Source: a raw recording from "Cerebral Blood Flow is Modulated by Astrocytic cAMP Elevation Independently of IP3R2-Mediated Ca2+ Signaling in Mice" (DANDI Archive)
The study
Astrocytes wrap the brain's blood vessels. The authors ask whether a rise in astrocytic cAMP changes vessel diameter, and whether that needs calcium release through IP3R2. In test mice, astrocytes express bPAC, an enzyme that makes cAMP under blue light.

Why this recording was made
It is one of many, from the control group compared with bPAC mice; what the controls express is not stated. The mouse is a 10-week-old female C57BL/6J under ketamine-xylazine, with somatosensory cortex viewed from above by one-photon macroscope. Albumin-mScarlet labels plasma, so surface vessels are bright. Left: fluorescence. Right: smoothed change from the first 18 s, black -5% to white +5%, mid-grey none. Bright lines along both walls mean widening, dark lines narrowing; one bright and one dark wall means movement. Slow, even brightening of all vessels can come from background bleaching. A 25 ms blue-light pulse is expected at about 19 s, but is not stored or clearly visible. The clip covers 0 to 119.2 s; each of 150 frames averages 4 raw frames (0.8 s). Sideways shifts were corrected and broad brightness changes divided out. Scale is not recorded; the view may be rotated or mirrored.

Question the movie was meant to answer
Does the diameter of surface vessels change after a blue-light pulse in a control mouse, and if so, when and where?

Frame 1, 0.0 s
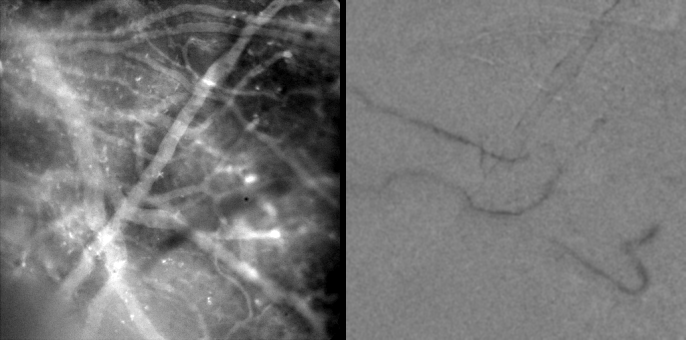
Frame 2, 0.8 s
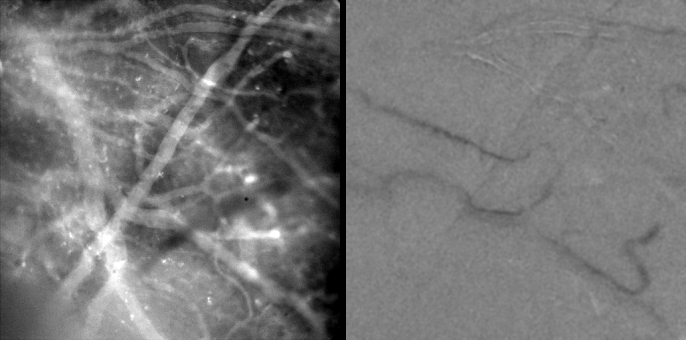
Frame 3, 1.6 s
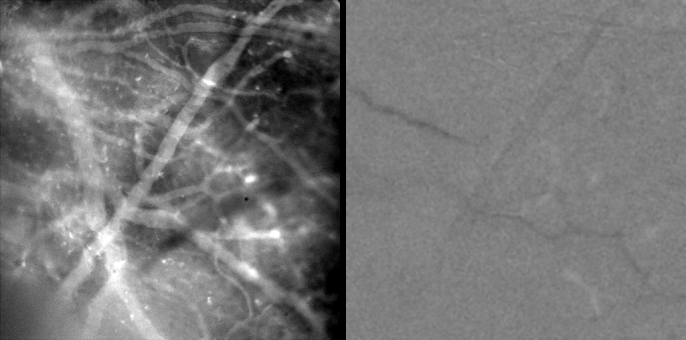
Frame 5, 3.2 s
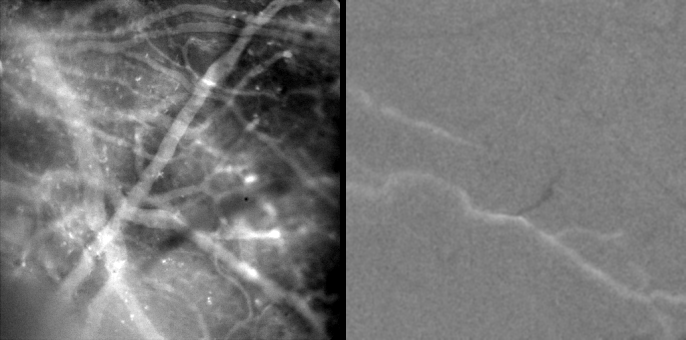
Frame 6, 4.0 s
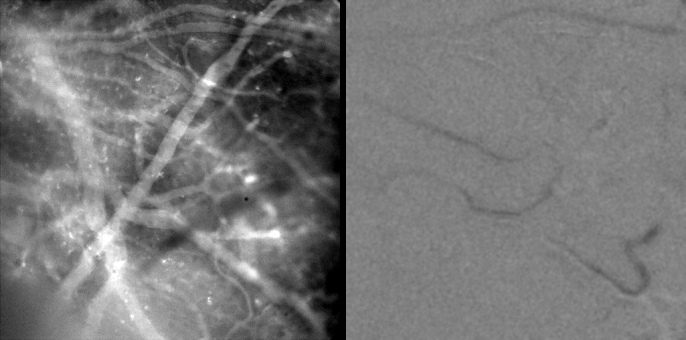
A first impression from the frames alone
A crossing network flares about every 4 s, thin vessels before broad ones, in opposite phase to the walls of a pial arteriole. Seen: the hook, side loop and crossing line switch along their whole length between dark (0.0, 0.8, 4.0 s) and bright (6.4, 27.2 s). At 3.2 and 23.2 s the broad course is bright while the hook is already dim, so the thin set leads. Paired lines on the lower arching arteriole change with the same rhythm; earlier notes measured narrowing of up to 3-4% at network flares. The trunk does not follow the rhythm. Known: plasma label dims where unlabelled red cells pack more densely, and raw sampling every 0.2 s can alias a heartbeat near 5 per second. Inference: an arterial pulse reaches a dural or pial artery, then its vein, and sampling slows it to a visible rhythm. If the 4 s period is real, it would be a vasomotor or pressure oscillation shared by two vessel beds. The opposite sign in the arteriole could reflect different transit phases, exchange of volume under a closed window, or opposite effects on contents and calibre. The rhythm predates the pulse, so light did not start it.

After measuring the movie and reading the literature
Overlying vessels flicker in step with surface arterioles
In anaesthetised mice, faint vessels that seem to lie over the brain brighten and dim about every four seconds in step with the width of brain-surface arterioles, mostly in opposite phase in one mouse but with mixed timing in a second.

The main limit first: heart rate, breathing, pressure, depth and unaveraged frames are missing, so the cause is untested; and the opposite sign, the most striking part of the finding, held in one mouse of two.

Over the cortex of this control mouse lies a winding set of vessels that barely shows in the mean image but dominates change over time, flaring every 4-5 s (0.258 Hz) with uneven height. The side loop leads the crossing line and left broad course by about 0.2 s; the far broad end is 1.6 s later. The first reader's order is right but mostly finer than a frame.

I measured arteriole width in the left panel. The lower arching arteriole is narrower at 22 of 24 flares, by 2.2% on average, and both walls move. I then tested without picking vessels: of 104 tiles of strongly varying vessel, 79 are coherent with arteriole width, and 73 of these are in opposite phase. The trunk, other movies' arterioles and time-shifted widths give none.

In a second field of the same mouse, 50 of 107 tiles are coherent, 36 opposite. In a second mouse 73 of 106 are coherent, but phases scatter: 22 opposite, 21 in phase, 30 between. So locking of the overlying network to pial arterioles appears in three of three testable movies from two mice, while opposition is this mouse's pattern. A further mouse has the rhythm without a measured arteriole, and two movies largely lack it.

Could sampling create it? Averaging four 0.2 s frames can hide a heartbeat near 5 per second as a slow rhythm, and the sharp shared peak suits that. Against it, flare height varies several-fold, vessels of one field differ in frequency and keep only moderate coherence, and phase slides along some vessels too slowly for a pulse wave, though other vessels show no slide. Dividing out brightness leaves a faint inverse halo, but cannot easily change a locally measured width while sparing the trunk. I favour a true slow oscillation of tone or pressure at about 75% and the alias at about 13%.

That the network is dural, and that brightness means plasma content, are inferences from anatomy and labelling. Scattered phase suggests vessel-dependent delay more than opposite regulation. The nearest opened paper reports opposed dural and pial diameters during running; pial vasomotion up to 0.25 Hz is known. What remains is locking at rest, cycle by cycle. The source paper could not be checked.

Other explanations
1. Aliased heartbeat near 5 per second (about 13%; the first reader's inference). Cannot be settled: raw 0.2 s frames, exposure time and heart rate are not available. For: one sharp shared peak, strong locking of arteriole width and network, silent trunk. Against: flare-height CV 0.5-0.9 and irregular intervals; coherence between network vessels in single fields only 0.33-0.75 (rec_16129978) and 0.33-0.60 (rec_16129987), with different peak frequencies; phase slides along some vessels, which an arterial pulse wave would cross in milliseconds (established knowledge); main peaks at 0.21-0.26 Hz in three mice would need closely similar heart rates.
2. Aliased or slow irregular breathing (about 8%). Four-frame averaging should weaken fast breathing; trunk width does not follow. Not recorded, so not excluded.
3. Normalisation, focus or shift artefact (about 3%). Dividing out broad brightness makes a faint inverse background around flares. But width uses local background; both walls move here and in rec_16129975 (one wall only in rec_16129978: r -0.68 and 0.06); trunk gives 0 of 104, 1 of 107, 0 of 106 tiles.
4. Light response (under 2%): the rhythm precedes the pulse.

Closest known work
Nearest: PMC4181491 (opened; Gao & Drew abstract). Most dural vessels (29 of 40) constrict during running while all pial vessels dilate. Same: the two beds can move oppositely, with diverse dural behaviour. Differs: behaviour-evoked, awake, diameters. Left as new: cycle-by-cycle locking at rest near 0.25 Hz under ketamine-xylazine, seen as plasma-label brightness, with phase that varies among overlying vessels.
PMC12361817 (passages): awake vasomotion, 0.05-0.25 Hz, from pial arterial walls to veins with 0.33 s delay; same band, no dural bed in the passages read.
PMC11931294 (passages): locomotion lowers haemoglobin in draining and meningeal veins; evoked.
PMC10487464 (passages): albumin-mScarlet macroscopy through skull thinned until dural vessels are visible; uses spontaneous arteriole diameter changes; no dural rhythm in the passages read.
PMC9606131 (passages): the plasma label; nothing relevant in the passages read.
PMC12715225 (not opened; abstract): arterial-tree vasomotion in anaesthetised rats.

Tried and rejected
General opposite phase: rejected by the phase-blind tile test, which holds in one mouse only. My earlier 25 of 27 flares in rec_16129978 came from a network vessel picked after seeing maps, and is withdrawn as evidence for sign. Chance between similar rhythms: rejected (other-movie arterioles and time shifts give 0 coherent tiles). Trunk motion or width as source: rejected. Display saturation: negligible. Heartbeat alias: disfavoured, not excluded. A search for arterioles with clear paired wall lines in rec_16129987, rec_16129991 and rec_16129984 was by eye only and gave none I measured. A first script failed on an import.

